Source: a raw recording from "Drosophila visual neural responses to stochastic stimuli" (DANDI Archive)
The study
The authors image neurons of the motion-detection circuit in the optic lobe of living fruit flies during visual stimulation, and alter ion channel expression in single cell types to ask how input timing sets the speed tuning of direction-selective T4 (light-edge) and T5 (dark-edge) cells.

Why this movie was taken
It is one of many recordings across genotypes. This female is, going by its label (T4T5_GC6f_Slo), a genetic control: slo overexpression transgene with no target cell type. T4 and T5 express GCaMP6f (brighter when calcium rises); two-photon excitation at 930 nm. Left: fluorescence, fixed contrast. Right: dF/F against each pixel's 25th percentile in the clip, -35.9% (black) to +325.7% (white), dim pixels damped. 195 frames, 0 to 59.69 s, about 0.31 s apart, each averaging 4 raw frames; only raw frames 1-780 of 12762. Times assume 13 Hz (the series header says 3 Hz, taken as an error). Scale is not recorded; orientation may be rotated or mirrored. Stimulus content and times are not stored. Frames appear already motion-corrected, so margins and jumps can be artefacts; stripes or uniform flicker are probably stray stimulus light. Bleaching is uncorrected. The clip was not chosen for its content and may be uneventful.

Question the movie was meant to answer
Does fluorescence in T4/T5 neurons of this control fly change during the session, and if so where and when?

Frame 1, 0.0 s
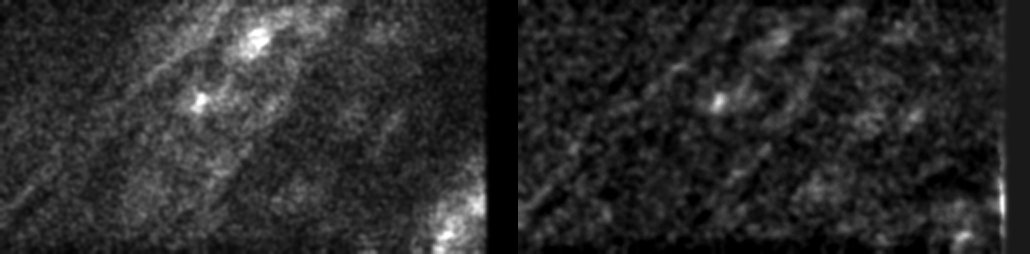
T4 and T5 neurons are the fly's first strongly direction-selective motion cells. From other work, T4 dendrites lie in the innermost medulla layer and T5 dendrites in the first lobula layer. Both send axons to the lobula plate, where four subtypes, each tuned to one cardinal direction, end in four stacked layers. Each dendrite compares inputs with different timing from neighbouring points in visual space, so motion in the preferred direction depolarises the cell, opens calcium channels and brightens GCaMP6f. Slo is a calcium-activated potassium channel that can shape input timing. Here its transgene should have no driver, so this fly tests whether the circuit behaves normally.

The labelled neurons now look mostly near their resting calcium level. Faint oblique bands of neurites, probably lobula plate layers or axon tracts, cross the tissue with two compact bright spots, and a brighter mass, perhaps neighbouring neuropil or cell bodies, lies at the corner. Brightness there reflects indicator amount as well as calcium. In dF/F, one compact spot stands clearly above its own baseline, possibly a locally active terminal, though one frame cannot exclude movement. The intense strip in the close-up follows the registration margin, so it is not evidence of neuronal activity.

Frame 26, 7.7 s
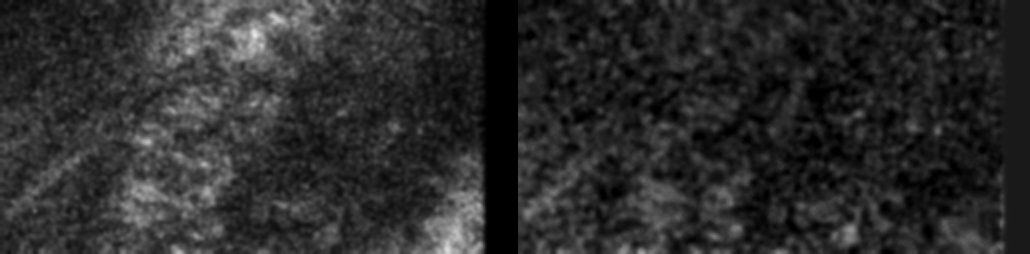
Several labelled neurites end a calcium rise together as the recording opens. The active-looking compact spot loses more than half of its excess within about 0.6 s and most of it by 1.2 s, with a weak remainder lasting a few seconds more. The upper band's bright spot peaks at 0.3 s and halves by 0.9 s, and the fine neurites on the flank fade over the same second. Pumps and exchangers clearing calcium would lower GCaMP6f at about this rate in several cells at once. The first sample is slightly displaced vertically and a small focal shift could contribute, but the corner mass keeps its brightness and pattern from 0.3 s onward, so movement alone is a poor explanation. What drove the earlier activity lies before the clip.

The labelled population then stays near baseline until about 7.1 s. By 7.7 s the lower half of the central neurite band is about 40% brighter than in the preceding seconds, across many processes, and a thin fibre beside it has begun to brighten too, as expected if neighbouring T4/T5 terminals share a visual input. The corner mass neither dims nor changes pattern as this happens, so calcium entry is more likely than a shift of the brain in depth.

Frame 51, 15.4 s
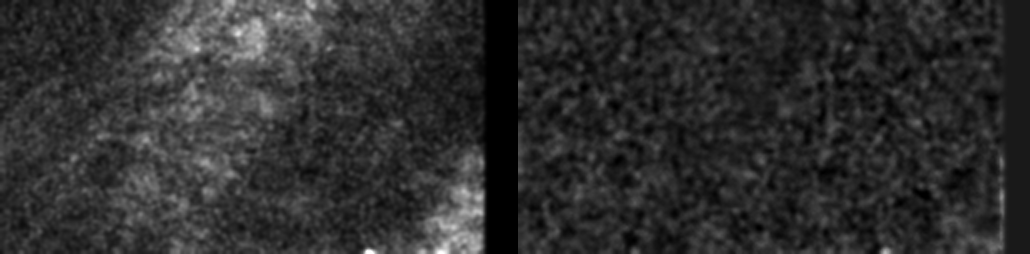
A group of T4/T5 neurites takes up calcium together, most probably in answer to a moving visual stimulus. The lower band, the thin fibre beside it and a compact swelling past the fibre's end all peak at 8.0 s, about 45%, 45% and 70% above their level in the preceding seconds. The lower band halves by 8.6 s, while the fibre and swelling hold until 8.9 s and halve by 9.2 s, a fall that GCaMP6f and calcium clearance can explain. The fibre could be an axon and the swelling a branch point or terminal, though the gap between them leaves that link a guess.

As the lower band falls, the upper band rises by up to 30%, until about 9.5 s, and spots at its far end stay bright somewhat longer. The lobula plate is a retinotopic map (PMC5582866), so activity travelling along the band is what a feature moving across the visual field would produce. The corner mass keeps its pattern and the tissue shifts only slightly, so movement does not explain the burst. Two other control flies also brighten between 7.7 and 9 s, which favours a shared stimulus over chance. A slow brightening that follows adds a similar amount to dim and bright tissue and is probably stray stimulus light. Afterwards the band shows no further burst to 15.4 s; isolated specks at 12.9 and 14.2 s do not persist.

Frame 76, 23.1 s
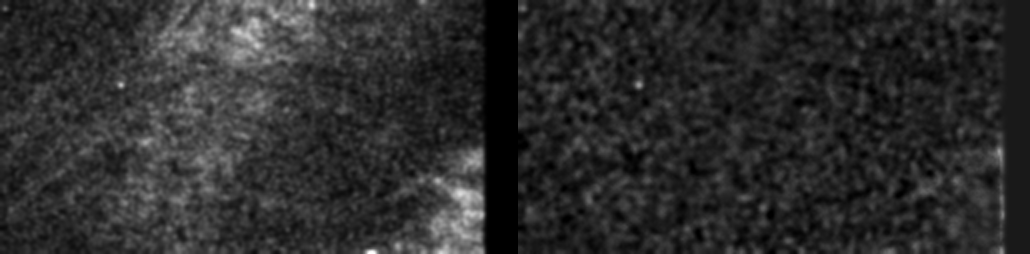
The T4/T5 population stays near resting calcium throughout this interval: neither the central neurite band nor its flanks show a burst in dF/F. In other recordings these cells are quiet without preferred-direction motion, because their inputs rarely depolarise them enough to drive calcium entry. Such motion may therefore be absent, or fall outside these cells' receptive fields; with stimulus times missing, the two cannot be separated. From about 20 s the whole field dims slightly, by similar amounts in dim and bright tissue, probably because less stray stimulus light reaches the detector.

The lasting local changes are at the corner mass. A compact spot beside it, seen only intermittently before, is bright at the imaging border in most samples from 15.4 s, probably because the tissue has crept just far enough for it to enter the field. By 21.8 s a small bright spot appears on the mass's edge facing the band, and by 23.1 s a thin process leads away from that edge with a weak, patchy dF/F increase. Local calcium entry is possible, but the mass's outline changes too, fine oblique fibres beyond the band become clearer and the band's texture softens, so a slight tissue shift is more likely. The compact speck beside the band at 23.1 s has no precursor, and is not yet evidence of an active terminal.

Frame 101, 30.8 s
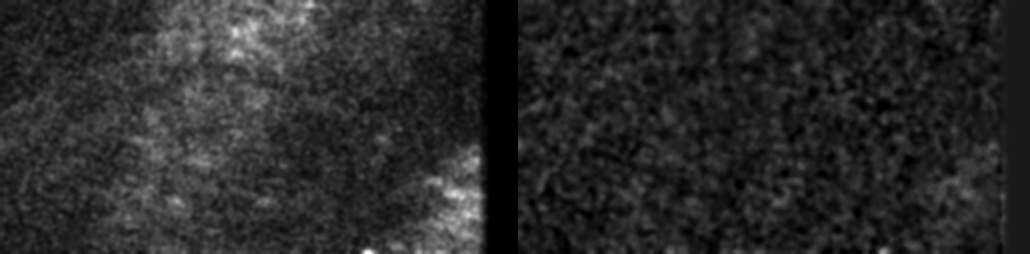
The T4/T5 population remains near resting calcium for another 7.7 s, with no lasting dF/F rise along the central neurite band, so there is still no sign of shared motion-evoked drive here. The speck beside the band at 23.1 s is gone by 24.3 s. A brief calcium event could clear that fast, but its isolation in one sampled moment fits noise equally well.

The corner mass keeps a weak, patchy excess over its baseline, but the patches change shape and place between samples while its branched edge also shifts. A depolarised terminal should brighten in place and then decay, so small tissue movements past sharp edges explain this better than calcium entry. The compact spot at the imaging border stays bright through most of the interval and drops out only in single samples, such as 26.2 s, when the whole tissue is briefly displaced sideways, and 29.5 s. Its loss and return within a sample or two, with the border cutting through it, point to drift exposing more or less of a bright terminal, although sustained local calcium remains possible.

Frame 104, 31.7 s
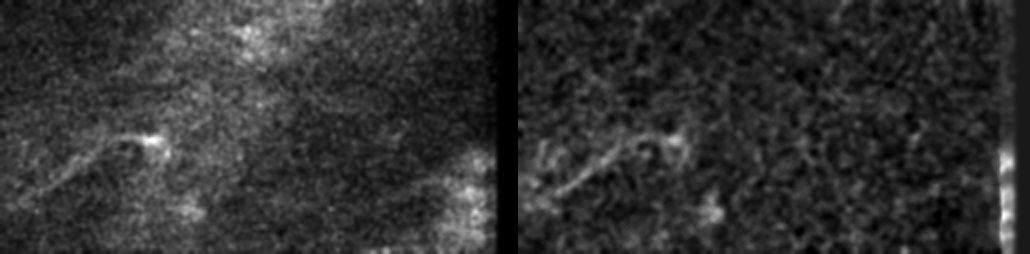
A thin T4/T5 neurite and a compact swelling at the edge of the band light up together again, with a smaller rise in the lower band beside them, most probably as calcium enters depolarised cells. The fibre is barely visible at 31.1 s, stands well above baseline by 31.4 s together with the swelling and a patch farther down the band, and peaks at 31.7 s, when the swelling's region is about 70% above its earlier level. Their position matches the pair seen at 8.0 s, and the curved process now joining them strengthens the guess that they belong to one cell, an axon with a terminal or branch point.

The rise is well under way at 31.4 s, before the registration margin shifts at 31.7 s, and the upper band and corner mass keep their patterns at that moment, so a neurite sliding through the focal plane is a weaker explanation. The episode comes about 24 s after the first, and two other control flies brighten again at 31.4 and about 32 s. A repeated visual stimulus would produce such timing; independent movements of separate flies would not. In other recordings, control T4/T5 cells hardly respond to full-field flashes (PMC13211874), so motion is the likelier trigger.

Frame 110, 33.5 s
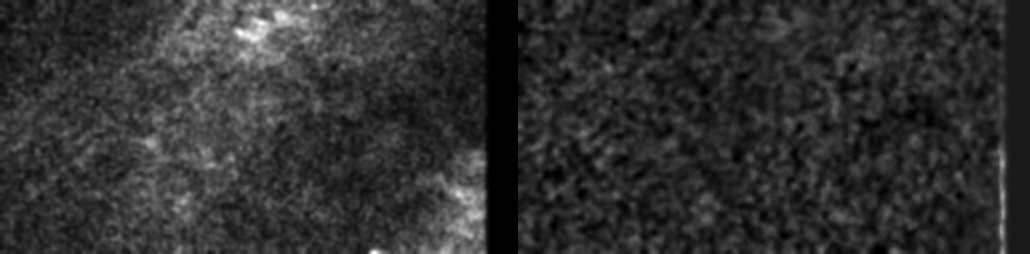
Activity passes from the band-edge fibre to the upper band, as expected if a stimulus moves across the retinotopic map. With sideways shifts allowed for, the fibre and swelling decline steadily from 31.7 s, halving by about 32.6 and 32.3 s, and are near baseline by 33.2 s. GCaMP6f would fall this way after calcium entry ends. The fibre's patchy, thinning appearance in single samples probably comes from small tissue movements.

As the fibre fades, the compact spot at the band's far end brightens, reaching about 20 to 25% above its earlier level at 32.3 s, and by 33.5 s further spots beyond it are bright as well. The same order, lower band and fibre first and upper band about a second later, was seen after 8 s. Parallel fibres that appear faintly nearby at 32.3 and 32.9 s could be axons of neighbouring cells recruited in turn. The tissue is displaced at 32.9 and 33.2 s, which blurs fine processes there and makes those two samples unreliable, but it does not account for the ordered rise and fall.

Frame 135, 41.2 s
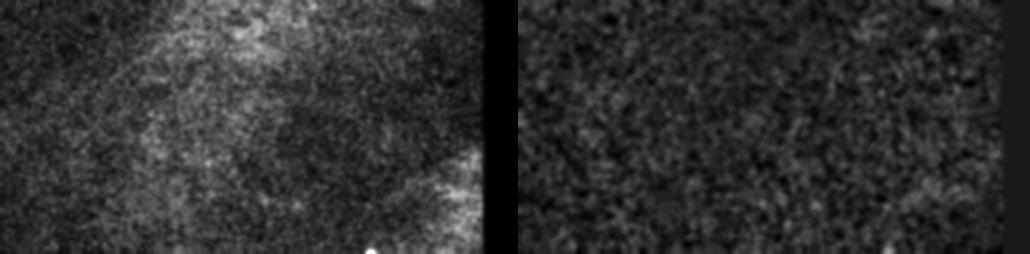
The wave of T4/T5 activity leaves the upper end of the band and the population then returns to rest. The compact spot there is back near its earlier level by 34.2 s, while spots farther along, at the edge of the imaged tissue, are brightest from 34.2 to 35.4 s and fade by 36.3 s. This step beyond the first spot continues the order seen since 31.4 s and fits terminals reached one after another by a moving stimulus. For the remaining 5 s the band shows no further burst.

The corner mass carries the only recurring signal after that. A weak, patchy excess along its branched edge is strongest along two processes at 38.8 s, nearly vanishes by 40.0 s and returns faintly by 41.2 s. Repeated calcium entry into neighbouring terminals could do this. However, the excess is greatest when the tissue has shifted furthest inward, and nearly absent at 40.0 s, when it has not. That match strengthens the earlier reading that tissue displacement moves bright processes across dimmer ground. The compact spot beside the mass also rises and falls at the imaging border, with the same ambiguity. Fibres in the lower band sharpen at 40.0 s and blur by 41.2 s without a matching dF/F rise, so the focal plane is probably shifting too.

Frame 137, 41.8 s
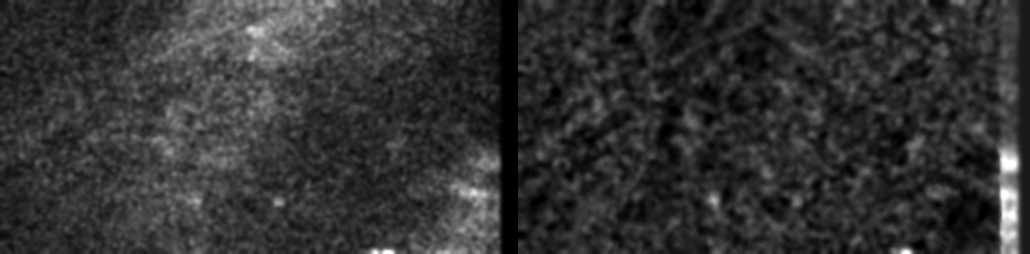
The T4/T5 tissue appears to have shifted sideways within about 0.3 s, with no clear calcium rise in its neurons. By 41.8 s, the bright patch at the band's upper end and the corner mass with its branches have moved together, by a similar amount and in the same direction as the registration margin. Calcium entry would brighten terminals where they sit, so a brain movement that registration did not fully cancel, or a registration error, fits better.

The compact spot at the imaging border now looks double, probably because one terminal was averaged in two positions, not because a second became active. The corner process exceeds baseline at 41.5 s, then its excess weakens at 41.8 s while the process stays bright in raw fluorescence, as displacement would produce. The intense strip is newly exposed corner mass measured against an almost empty baseline. Thin fibres and a small spot in the band now stand out faintly in dF/F, without any shared rise across the population.

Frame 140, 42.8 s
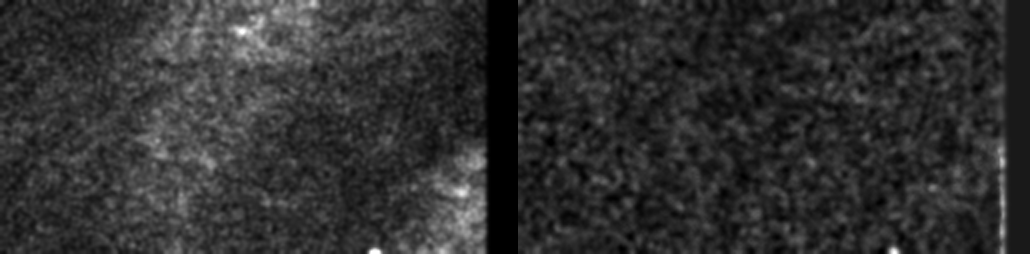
The T4/T5 tissue slides back over about 0.7 s, and its neurons stay near resting calcium. The upper band's bright patch and the corner mass shift together with the registration margin, reversing the displacement at 41.8 s. Most of the return is over by 42.5 s, and the smeared corner process at 42.2 s suggests the tissue was still moving while those raw frames were averaged. The border spot is single again from 42.2 s, which supports the earlier reading that one terminal had been averaged in two positions.

The thin fibres and the small spot in the lower band lose their dF/F excess by 42.2 s. A brief calcium transient in one terminal could clear nearly that fast, but the fibres and separate spots fade together as the tissue moves, so a small depth change is more likely. The border spot's excess weakens at 42.5 s and recovers at 42.8 s, while the corner process sharpens. Slight refocusing could do both, although local calcium entry at the spot cannot be excluded.

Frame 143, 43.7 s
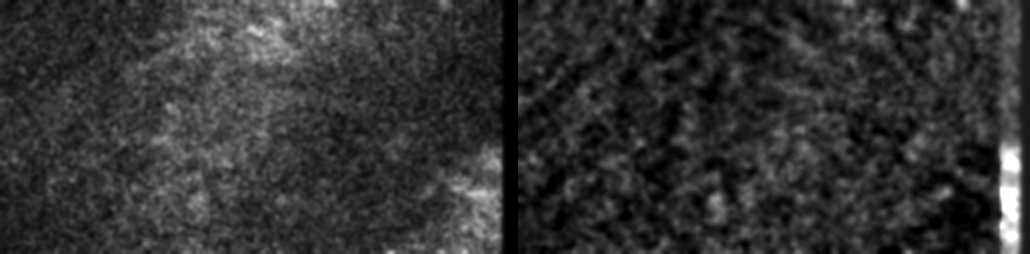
The T4/T5 tissue jumps sideways again within about 0.3 s, repeating the 41.8 s displacement, with no sign that its neurons raise their calcium together. Through 43.4 s the band and corner mass keep their positions. By 43.7 s the upper band's bright patch, a lower-band spot and the corner mass have all shifted the same way as the registration margin. The lower-band spot now exceeds baseline but was already visible before the jump, so it has probably moved onto dimmer ground rather than become active. Dark patches inside the corner mass, beside the intense strip of newly exposed tissue, fit displacement too.

Beforehand, a curved process sharpens along the mass's edge at 43.1 s with a weak excess, then softens as the band's texture changes, probably through a small depth shift. The border spot loses much of its excess at 43.4 s, before the sideways jump, while being cut further by the imaging border, and is almost out of the field at 43.7 s. Falling calcium could contribute, but loss of the terminal from view explains it without any.

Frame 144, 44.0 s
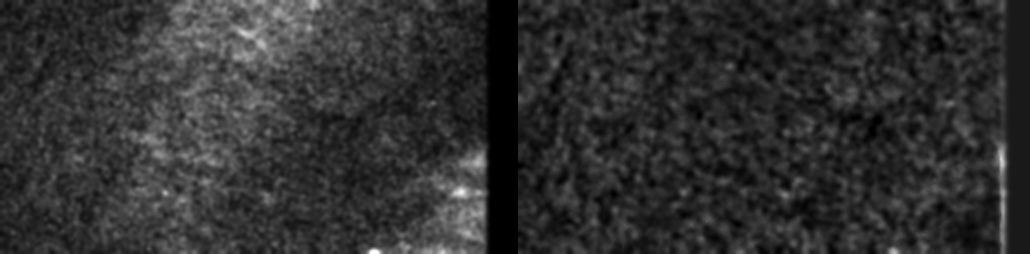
The T4/T5 tissue returns almost fully to its usual position within about 0.3 s, faster than the 0.7 s return after the 41.8 s jump, and its neurons remain near resting calcium. The upper band's bright patch and the corner mass move back together with the registration margin. At the same time, the lower-band spot loses its dF/F excess and the dark patches inside the corner mass fill in. Opposite-signed changes vanishing together fit bright processes realigning with their own baseline; calcium clearance would explain only the fading excess.

The compact spot at the imaging border is bright again, with a modest excess, which supports the earlier view that it had left the field rather than lost calcium. A small calcium rise there remains possible. Two brief sideways excursions about 2 s apart could reflect the fly's own body or muscle movements, but registration error is also possible. The band shows no shared response.

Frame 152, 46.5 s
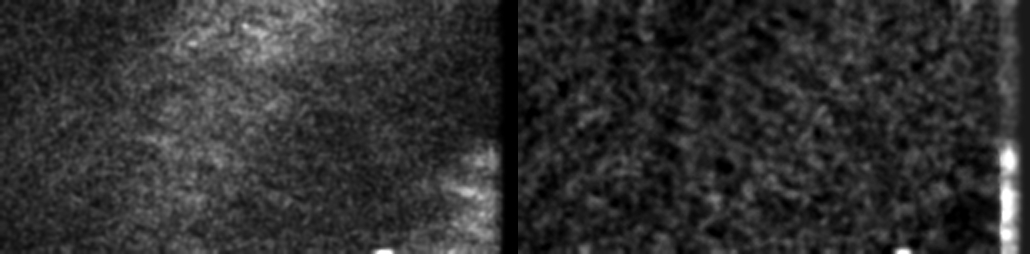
The T4/T5 neurons stay near resting calcium for another 2.5 s, and the main event is a third sideways displacement of the tissue. The corner mass and the border spot hold their places through 45.5 s. By 46.5 s both have moved with the registration margin, as in the jumps at 41.8 and 43.7 s. A faint extra strip at 46.2 s suggests that only some of the raw frames averaged there were displaced. Dark patches open inside the corner mass as the strip beside it brightens, as expected when bright processes leave their own baseline positions. Repetition every 2 to 3 s could reflect fly movements, but registration error remains possible.

Before the jump, the corner process sharpens at 44.9 s with a weak excess along its length, which softens by 45.2 s. Brief calcium entry could do this, but the upper band's bright patch sharpens too, so a small focal shift is more likely. The band shows no shared rise.

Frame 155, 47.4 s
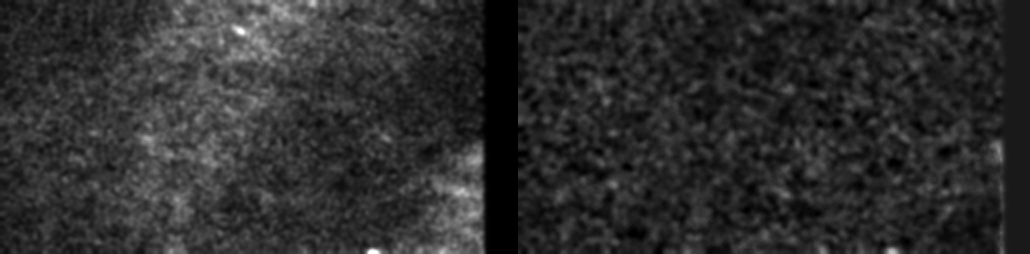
The T4/T5 tissue stays displaced until 47.1 s, then returns close to its usual position within about 0.3 s, without a lasting calcium rise across its neurons. By 47.4 s the corner mass and border spot have moved back with the registration margin, and the dark patches in the mass have filled in. The border spot stays bright in raw fluorescence while its dF/F excess falls clearly, though not to baseline, so part of that excess came from the terminal lying over a dimmer background, not from calcium entry.

While displaced, the tissue probably also moved in depth. Several parallel oblique fibres on the band's flank away from the corner mass stand out at 46.8 s and are mostly lost by 47.1 s. Weak patches in the upper band persist through 47.1 s and vanish with the return; brief local calcium cannot be excluded, but misalignment explains them. The upper band's compact spot sharpens at 47.4 s with no dF/F excess, as expected if it has returned to its usual plane.

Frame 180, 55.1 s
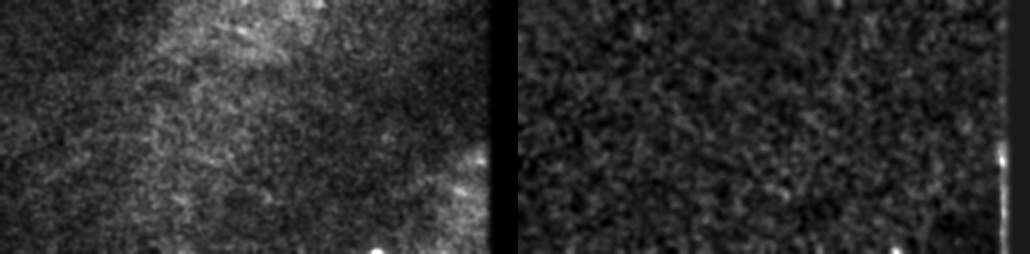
The T4/T5 population stays near resting calcium, but one compact structure beside the lower band gives the clearest local change of this interval. It stands out in raw fluorescence and dF/F at 51.4 s, weakens for the next three samples, stands out again at 52.6 s and persists only faintly at 53.8 and 55.1 s. A small terminal or neurite swelling admitting calcium could do this. However, the tissue slides sideways and back while the structure is weak, and a neighbouring band spot also sharpens at 52.6 s with little dF/F excess, so a structure passing in and out of focus is at least as likely.

The tissue is briefly displaced at 48.6 s, when the border spot looks drawn out, and at 49.5 s, is back by 49.8 s and is displaced again around 52.0 s. The corner process exceeds baseline at 48.6, 51.1 and 52.6 s, then fades. Its excess now occurs with the margin shifted outward, so the earlier link to inward shifts does not hold generally; depth movement or local calcium entry remains possible.

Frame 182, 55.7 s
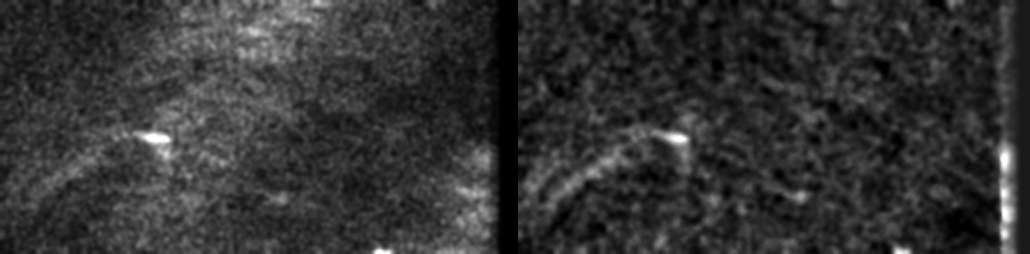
The T4/T5 neurite and its swelling at the band's edge brighten again within about 0.6 s, most probably through calcium entry evoked by a repeated visual stimulus. Both are faint at 55.4 s. By 55.7 s the swelling is the strongest feature in the band, its region about 75% above its level in the preceding seconds, with a curved, patchy fibre running into it and a short branch leaving its other side. This matches the pair seen at 8.0 and 31.7 s, which supports the view that they form one continuous structure, possibly an axon with a branch point or terminal. The neighbouring band rises by a smaller amount.

The swelling still brightens when its sideways displacement is allowed for, so that displacement does not explain it. The upper band's spot blurs and a spot beside the lower band reappears, so a small depth shift may add to the change. Onset about 24 s after the previous episode, as that one followed the first, is too regular to be likely for spontaneous fly movement, and another control fly lights its own neurites at this moment. The stimulus content is still unknown, but its repeat is now visible in the cells.

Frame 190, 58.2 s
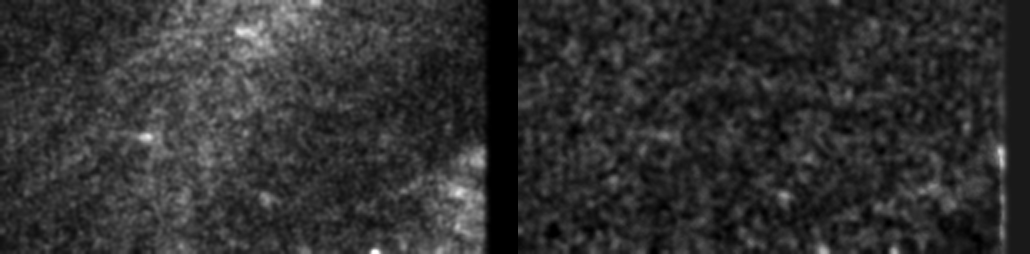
More T4/T5 neurites join the fibre and swelling in turn, as expected if a moving stimulus drives neighbouring cells one after another. At 56.0 s the fibre sharpens along its length and parallel fibres emerge on the same flank. By 56.6 s these stand out clearly, along with a second compact spot higher in the band, and a short process on its far side is brightest at 56.9 s. Activity thus again moves from the lower toward the upper band, though through different neurites. The focal plane has probably drifted over the minute, so it now cuts another set of processes; the upper band's usual spot shows little rise this time.

The tissue is displaced sideways from 55.7 to 56.9 s, which distorts dF/F, but the order survives when that shift is allowed for. The fibre and swelling halve by 57.2 s and the other neurites weaken by 57.5 s, about as calcium clearance and GCaMP6f allow. The swelling brightens again at 57.8 s, when the upper spot also recovers, and has partly faded by 58.2 s. A second, weaker calcium entry could do that, but refocusing is as likely because unrelated structures sharpen with it.

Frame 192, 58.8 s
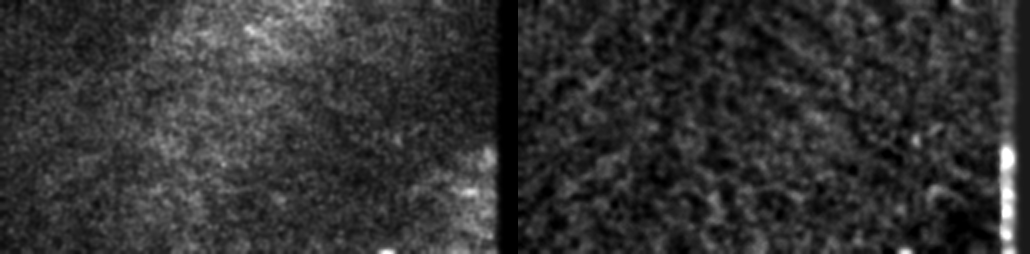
The T4/T5 tissue moves again, apparently first in depth and then sideways, while its neurons show no shared calcium rise. At 58.5 s the swelling at the band's edge drops out, the upper band's spot blurs and a short process appears within the band, although the border spot and corner mass have barely moved. The swelling still held part of its excess at 58.2 s and loses nearly all of it within 0.3 s, faster than its earlier fall, so a focal shift probably adds to the last of its calcium being cleared.

By 58.8 s the border spot, corner mass and faint spot beside the lower band have shifted together with the registration margin, as in the earlier jumps. The corner process regains a weak, arched excess beside dark patches in the mass, as misalignment would produce. A speck between band and mass first appears at 58.8 s, too briefly to show an active terminal.

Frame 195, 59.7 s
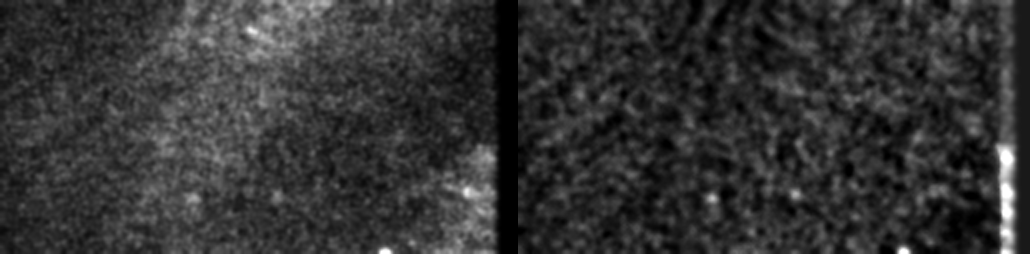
The T4/T5 neurons end the clip near resting calcium, with their tissue still displaced sideways, as the unchanged registration margin and border spot show. Two compact swellings, one in the lower band and one beside it, become sharp and modestly exceed baseline by 59.7 s, after weaker, diffuse traces from 58.8 to 59.4 s. Because the displacement is steady, it could sustain an excess but not explain this late sharpening. Joint calcium entry could, but a thin arched process at the corner mass appears at 59.4 s and fades by 59.7 s while the upper spot changes shape, so a focal shift is more likely. The speck between band and mass leaves faint traces until 59.4 s.

Over this minute, the control fly answers three times, near 8, 32 and 56 s, each time in the band-edge fibre and swelling and then farther up the band. The 24 s spacing, shared with other control flies, makes a repeated visual stimulus the likely cause and calcium entry the likely signal. The response is local rather than field-wide, as expected for cells with small receptive fields. Without the stimulus record, direction and speed tuning, and so whether they are normal, cannot be judged.

